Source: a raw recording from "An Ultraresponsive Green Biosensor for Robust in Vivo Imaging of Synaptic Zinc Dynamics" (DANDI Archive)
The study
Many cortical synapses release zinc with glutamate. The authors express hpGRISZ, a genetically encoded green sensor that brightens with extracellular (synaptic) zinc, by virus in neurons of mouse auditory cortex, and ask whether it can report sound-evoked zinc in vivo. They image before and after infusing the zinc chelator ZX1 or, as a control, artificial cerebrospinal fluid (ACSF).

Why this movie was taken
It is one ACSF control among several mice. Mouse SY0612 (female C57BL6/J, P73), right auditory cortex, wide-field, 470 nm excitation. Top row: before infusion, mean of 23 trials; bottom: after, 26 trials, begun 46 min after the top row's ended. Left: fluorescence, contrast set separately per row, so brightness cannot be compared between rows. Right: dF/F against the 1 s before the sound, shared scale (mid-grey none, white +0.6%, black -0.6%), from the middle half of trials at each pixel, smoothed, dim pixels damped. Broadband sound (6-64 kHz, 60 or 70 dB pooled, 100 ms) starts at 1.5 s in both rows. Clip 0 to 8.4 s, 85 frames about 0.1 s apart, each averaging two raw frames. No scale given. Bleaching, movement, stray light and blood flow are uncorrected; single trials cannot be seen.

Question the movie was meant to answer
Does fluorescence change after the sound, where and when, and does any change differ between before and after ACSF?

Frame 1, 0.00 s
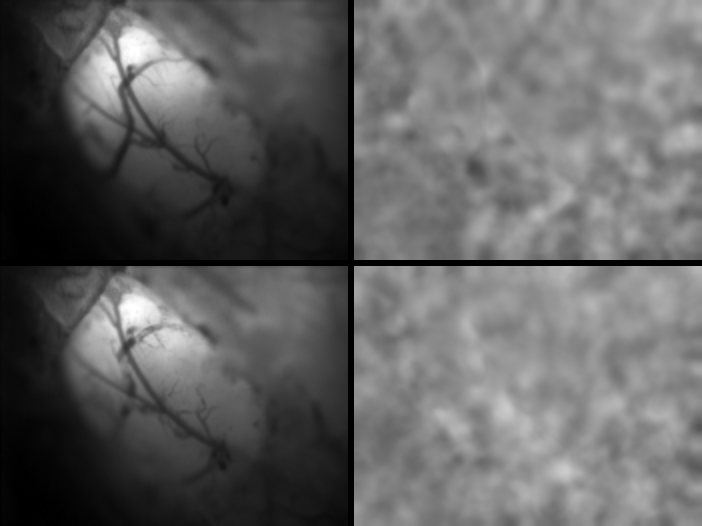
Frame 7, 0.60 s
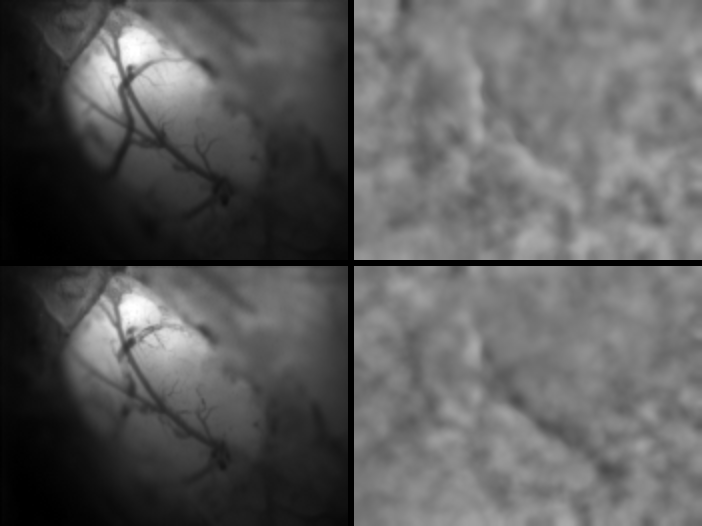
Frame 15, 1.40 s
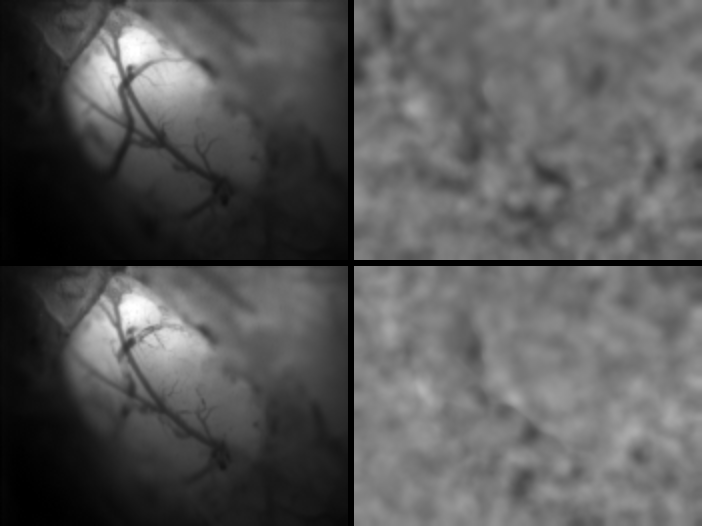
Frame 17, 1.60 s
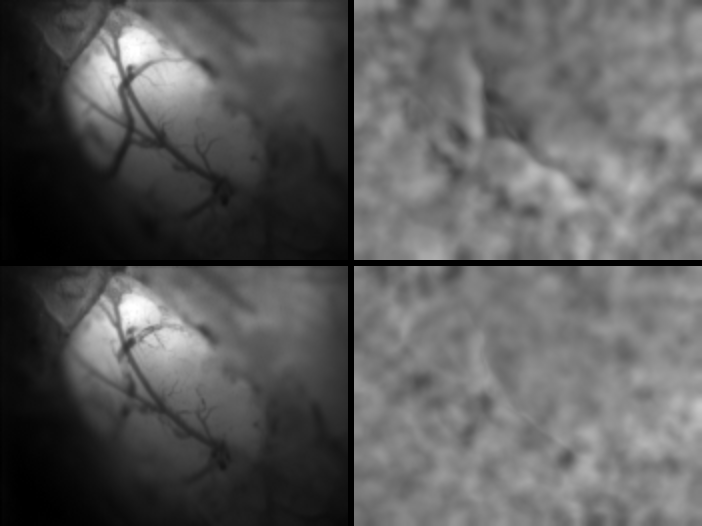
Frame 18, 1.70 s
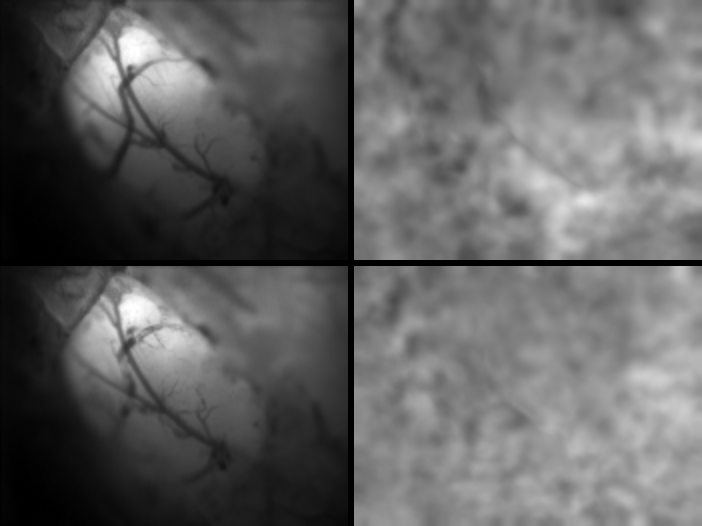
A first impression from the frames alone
Two pial branches fade or fragment between the sessions of a vehicle control. The thick dark branch below the main fork is much paler after ACSF, and the arching branch looks broken into segments, while the oblique vessel stays sharp. Selective loss argues against a general change of focus or contrast. Haemoglobin gives the contrast, so these branches probably hold less blood, or are hidden by fluid or tissue above them. A vehicle infusion that alters perfusion would confound any before-after comparison of a sensor, including the chelator arm.

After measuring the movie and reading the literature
A surface vessel empties during a control experiment
In one mouse given only artificial brain fluid, one thick vessel on the brain surface lost more than half of its dark blood contrast between two recordings, leaving dark remnants along its course, while neighbouring vessels stayed; a similar loss is clear in one and weaker in another of five other mice opened.

What is missing comes first: nothing here measures flow, and there is no focal stack, no frame between the sessions and no un-infused mouse. The cause is untested.

What is seen: blood looks dark against green cortex. In SY0612, given only ACSF, one thick surface branch lost most of its darkness between sessions. Its lower part fell to 0.36 of its contrast, stable to path placement; its upper part to about 0.4, less securely (0.18-0.60). Oblique, trunk and crossing vessels kept 0.76-0.93, so they faded a little too. The branch centre brightened in raw units while its flanks dimmed. Loss was patchy: near-intact contrast at y=62-64 and a remnant at y=73, with almost none between.

The second named vessel fails. The arch is irregular and shifted, but keeps 0.85 near the fork and does not fall further out.

Could processing make this? Each row is one average of 23 or 26 trials, so when the loss happened, or whether it changed within a session, cannot be seen. Blur or movement large enough to fade the lower branch as much would also cut the preserved vessels to about 0.3-0.4. Display scale cancels in contrast. A patchy film over the lower end is not excluded.

The best reading is that the lumen lost blood, leaving red cells in a few stretches. That the vessel is a vein, and that flow stopped, are inferences.

Of five other movies, SY0507 (chelator) shows a clear loss, to 0.27 with a remnant; SY0604 (ACSF) a weak one, 0.43-0.62 in a faint branch whose far part darkened. SY0528 paled in its thick vessels (0.56-0.71) without gaps; two movies could not be compared. So patchy loss is seen in 3 of 4 comparable mice, across both arms. This suggests the exposed preparation or pipette rather than ACSF alone, but with no un-infused control the first reader's claim that infusion altered perfusion is untested.

Haemoglobin can mimic sensor signals (PMC12119086). Evoked responses kept 0.37, 0.65 and 1.07 in the ACSF mice, yet the third also had paler thick vessels, so no link is shown.

The source paper could not be found or read. The nearest opened paper, PMC4245213, already reports pial vessel loss in open-skull windows. What remains is a practical caution: in this vehicle control the visible circulation did not stay constant.

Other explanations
1) Focus, tilt or averaging over movement (5% as main cause in SY0612): simulated and fails selectivity. 2) Local fluid, haze or tissue over the vessel (12%): an even film should brighten the flanks too and fade the crossing vessel; flanks darken and the crossing vessel keeps 0.76. A patchy film over the lower end, where a dark blur also disappears, is not excluded. 3) Dural or surface vessel torn, stripped or compressed (15%; overlaps the main reading): remnants lie in the old course, so it did not move away whole. 4) Artery constricting (10%): would narrow evenly rather than leave islands; vessel type not measured. 5) Display scaling: excluded, since contrast is within-image and raw values change in opposite directions. SY0528 was first put down to defocus; that was wrong: blur would fade its thin vessel most (0.33 at sigma 2) but the thin vessel keeps 0.76 and the thick ones 0.56-0.71, so less blood or a haze are both open there.

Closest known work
Nearest: PMC4245213 (opened): open-skull windows lose pial vessel detail (thinned skull preserves about 15% more), put down to bleeding and tearing. Same: surface vessels lost through preparation. Differs: compares window types; does not follow one vessel across a vehicle infusion. PMC5997957 (opened): FeCl3 thrombosis of a cortical ascending vein abolishes its flow; deliberate. PMC12119086 (opened): haemoglobin occlusion changes GFP signals by amounts like those of sensors; seconds-long changes, not lasting loss. PMC9036111 (opened): craniotomy protocol warning of injury to pial vessels. PMC5876454 (opened): ZX1 and vehicle infusion; passages read mention no vessel loss. Left as new: only that such loss is seen in a vehicle control of this data set.

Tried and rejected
Automatic ridge detection found only 5.6% of SY0612 ridge pixels (9.1% of strong ones) below half their contrast, 1.6% (0%) in SY0604, 4.0% (3.7%) in SY0528 and 21.6% (51.4%) in SY0507; the loss is therefore small in area in SY0612. It did not detect SY0604's faint lower branch, so hand paths were used, placed after seeing the loss (selection bias). It found no vessel present only after (0% in all four). Some segments darken instead: SY0604 right part 1.56, SY0507 right vessel 1.92. Tissue left of the branch darkens more (ln ratio -0.31 to -0.38) than right (-0.19 to -0.24), but bleaching or lighting is not separable from absorption, so no venous territory is claimed.

